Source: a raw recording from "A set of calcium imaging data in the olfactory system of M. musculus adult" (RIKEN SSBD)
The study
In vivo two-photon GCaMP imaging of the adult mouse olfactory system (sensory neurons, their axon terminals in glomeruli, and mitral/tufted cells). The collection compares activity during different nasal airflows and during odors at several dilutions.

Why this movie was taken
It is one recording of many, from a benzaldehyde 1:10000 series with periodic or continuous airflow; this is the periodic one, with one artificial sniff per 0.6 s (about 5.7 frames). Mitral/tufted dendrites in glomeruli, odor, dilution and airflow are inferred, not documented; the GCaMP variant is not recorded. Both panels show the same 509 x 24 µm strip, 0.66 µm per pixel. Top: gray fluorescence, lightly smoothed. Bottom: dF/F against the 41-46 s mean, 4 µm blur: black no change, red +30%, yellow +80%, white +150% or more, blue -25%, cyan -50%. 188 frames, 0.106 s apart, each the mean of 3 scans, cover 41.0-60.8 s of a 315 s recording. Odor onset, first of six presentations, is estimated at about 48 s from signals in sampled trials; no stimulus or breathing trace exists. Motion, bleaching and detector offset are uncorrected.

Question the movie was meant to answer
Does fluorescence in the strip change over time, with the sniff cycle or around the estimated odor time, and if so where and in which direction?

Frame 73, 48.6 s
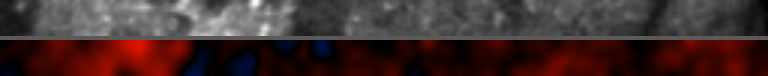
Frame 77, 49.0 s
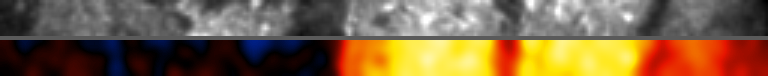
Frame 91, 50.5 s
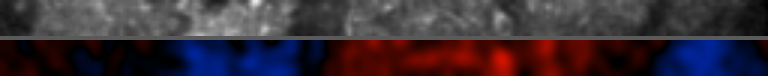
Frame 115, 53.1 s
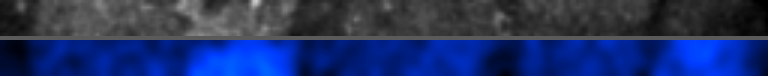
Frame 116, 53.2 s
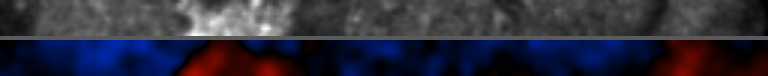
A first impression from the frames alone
Odor removes one glomerulus's sniff peaks but spares the glomerulus in between. Seen: for about three sniffs the neighbour's peaks fall to about +2, -2 and +4%, against 7-21% before, and return to about 15% at 51.0 s. The brightest glomerulus keeps peaks of 13-24% although it lies nearer the odor-driven pair. The neighbour's troughs at 49.5 and 50.0 s look ordinary, so the upstroke is missing and the floor is not lowered. Inference: this favours loss of phasic excitatory drive (presynaptic inhibition, or benzaldehyde antagonising that receptor or its airflow response) or selective long-range inhibition, over inhibition that spreads with distance. Known: interglomerular inhibition can be sparse, and odors can antagonise receptors. A low calcium floor could hide extra hyperpolarisation.

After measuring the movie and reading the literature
Odor briefly quiets one glomerulus, largely spares another
In one odor presentation, one glomerulus dims for three artificial sniffs, its floor dropping as well as its peaks, while a brighter glomerulus nearer the odor-activated ones stays within its normal range; this fits the selective odor suppression already described in the mouse olfactory bulb.

What cannot be tested comes first: this is one glomerulus in one odor presentation, with one weaker repeat in the only other movie. The remaining presentations, an odor-free control trial, input imaging and drugs are unavailable.

In periodic airflow the glomeruli rise and fall with the 0.6 s artificial sniff. The rhythm nearly vanishes in continuous flow, so it is largely driven by airflow pulses. At about 49 s two middle glomeruli light up strongly, and the leftmost large glomerulus does the opposite.

Its peaks at the three odor sniffs are +3.7, -3.0 and +5.8%: 3 of 3 lie below all 30 odor-free peaks, and their mean lies below all 26 odor-free runs of three. They recover by about 51 s. The bright glomerulus between it and the excited pair has 0 of 3 peaks below its odor-free range. They are somewhat low, with only 3 of 26 runs lower, so 'spared' means no clear loss, not no change.

The reader's second claim fails. Two of three troughs are the deepest in the movie (-29.2, -30.4%; odor-free deepest -26.9), and the upstroke shrinks rather than vanishes: 23, 26 and 36 points against a usual 44, the third within range. The lapse fits an 11% downward shift plus a 30% loss of rhythm. The argument for purely phasic loss of excitation therefore does not stand. A low floor does not prove hyperpolarisation either, since a slow indicator sinks when upstrokes shrink.

Processing is an unlikely cause. Matched for sniff phase, the fall is still 11.6 points; no pixel in the glomerulus is clipped; lateral shift is under 0.1 source pixel; scattered light would raise the signal. Depth motion is unmeasured.

In continuous airflow the same glomerulus averages -5.4% at the odor, lower than all 132 overlapping odor-free windows, but a six-frame average is barely outside and a deeper single frame occurs without odor. This supports a dip, not loss of sniff peaks.

The best explanation is glomerulus-selective odor suppression (0.8). Its cause is untested. Published work weighs against GABA-B presynaptic inhibition (PMC8578712) and towards reduced glutamate input (PMC8059884); sparse lateral inhibition is also published. The larger fall in the farther glomerulus disfavours inhibition that simply fades with distance, though a 24 µm strip hides most neighbours.

Selective suppression is established. Only the per-sniff detail is left, and the likely source paper could not be opened.

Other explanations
None of the first three can be tested in these pixels; the weights are judgement from published work.
1. Receptor-level inhibition by benzaldehyde of basal or airflow-driven firing (about 0.4 of the mechanism). For: PMC8059884 found suppression nearly always accompanied by reduced glutamate. Against: no input imaging here.
2. Sparse lateral inhibition from glomeruli in or outside the strip (about 0.4). For: follows the odor pair by about two frames; PMC6367436. Against: PMC8059884 saw little evidence for it as the main cause.
3. GABA-B presynaptic inhibition, favoured by the reader (about 0.1). Against: suppression survived GABA-B blockade in PMC8578712; D2 control is not excluded.
4. Motion, focus, bleaching or bleed-through (about 0.06). Against: shift under 0.1 source px, recovery in 2 s, no like-sized fall elsewhere, wrong sign for scatter. For: depth motion unmeasured, template match slightly lower.
5. Chance lapse (about 0.05). Against: 0 of 26 odor-free runs come near. For: one presentation only.
6. Distance-graded surround inhibition. Disfavoured: the brightest lies about 36 µm from the odor pair, the neighbour about 111 µm (region borders), yet the neighbour falls far more. Not excluded: a small dip in the brightest, or an active glomerulus just outside a 24 µm strip.

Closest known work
Nearest opened: PMC8578712. Same - artificial sniffing, mitral/tufted GCaMP, some glomeruli suppressed by odor while others are excited. Differs - other odors, pharmacology; suppression survives GABA-B block and is removed by APV+NBQX. Left as new: only the sniff-by-sniff description (floor shift plus 30% loss of a clean-air rhythm) in one glomerulus, which is detail rather than a new phenomenon.
PMC8059884 (opened): calcium suppression in single glomeruli mirrored in glutamate; pure suppression in 7.2% (54/748) of glomerulus-odor pairs in its glutamate panel; no widespread surround inhibition. No floor/peak analysis of a clean-air rhythm in the passages read.
PMC11908152 (opened): excited and suppressed mitral/tufted glomeruli with odors including benzaldehyde, awake mice; concentration series, not sniff cycles.
PMC6597857 (opened): artificial inhalation; inhalation-linked suppression in 8 of 93 mitral and 5 of 240 superficial tufted responses.
PMC6367436 (opened): lateral inhibition from a handful of unorganised glomeruli, by optogenetics.
PMC7335155 (opened): antagonism in sensory neurons, inhibitory responses at glomeruli; mixtures, not airflow rhythm.
PMC13116878 (opened): basal glomerular activity partly airflow-driven, permitting graded decreases to odor.
Economo 2016 and Inagaki 2020 were seen only as citations, not opened.

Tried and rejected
Sampling jitter from 5.7 frames per sniff: phase-matched comparison keeps -11.6 points. Drift, rhythm, dark background and gap removed: still -11.7% (odor-free minimum -3.2). Averaging of 3 scans and the strip excerpt can blunt peaks but act on all sniffs alike; the 4 µm blur and the 41-46 s baseline belong to the color panel, and the gray panel was measured instead; display clipping is absent in the neighbour. The unsubtracted detector offset rescales percentages but cannot make a three-sniff change.
Results against the reading: with the gap as a predictor the brightest falls -6.2% (odor-free minimum -3.5); the gap rises with the adjacent odor pair, so this may be over-subtraction, but a small dip stays possible. In continuous airflow a deeper odor-free frame exists, and gain there cannot be estimated.
A phase shift instead of suppression: 5 degrees, inside the odor-free range of -9 to +12. One script failed and was rerun.

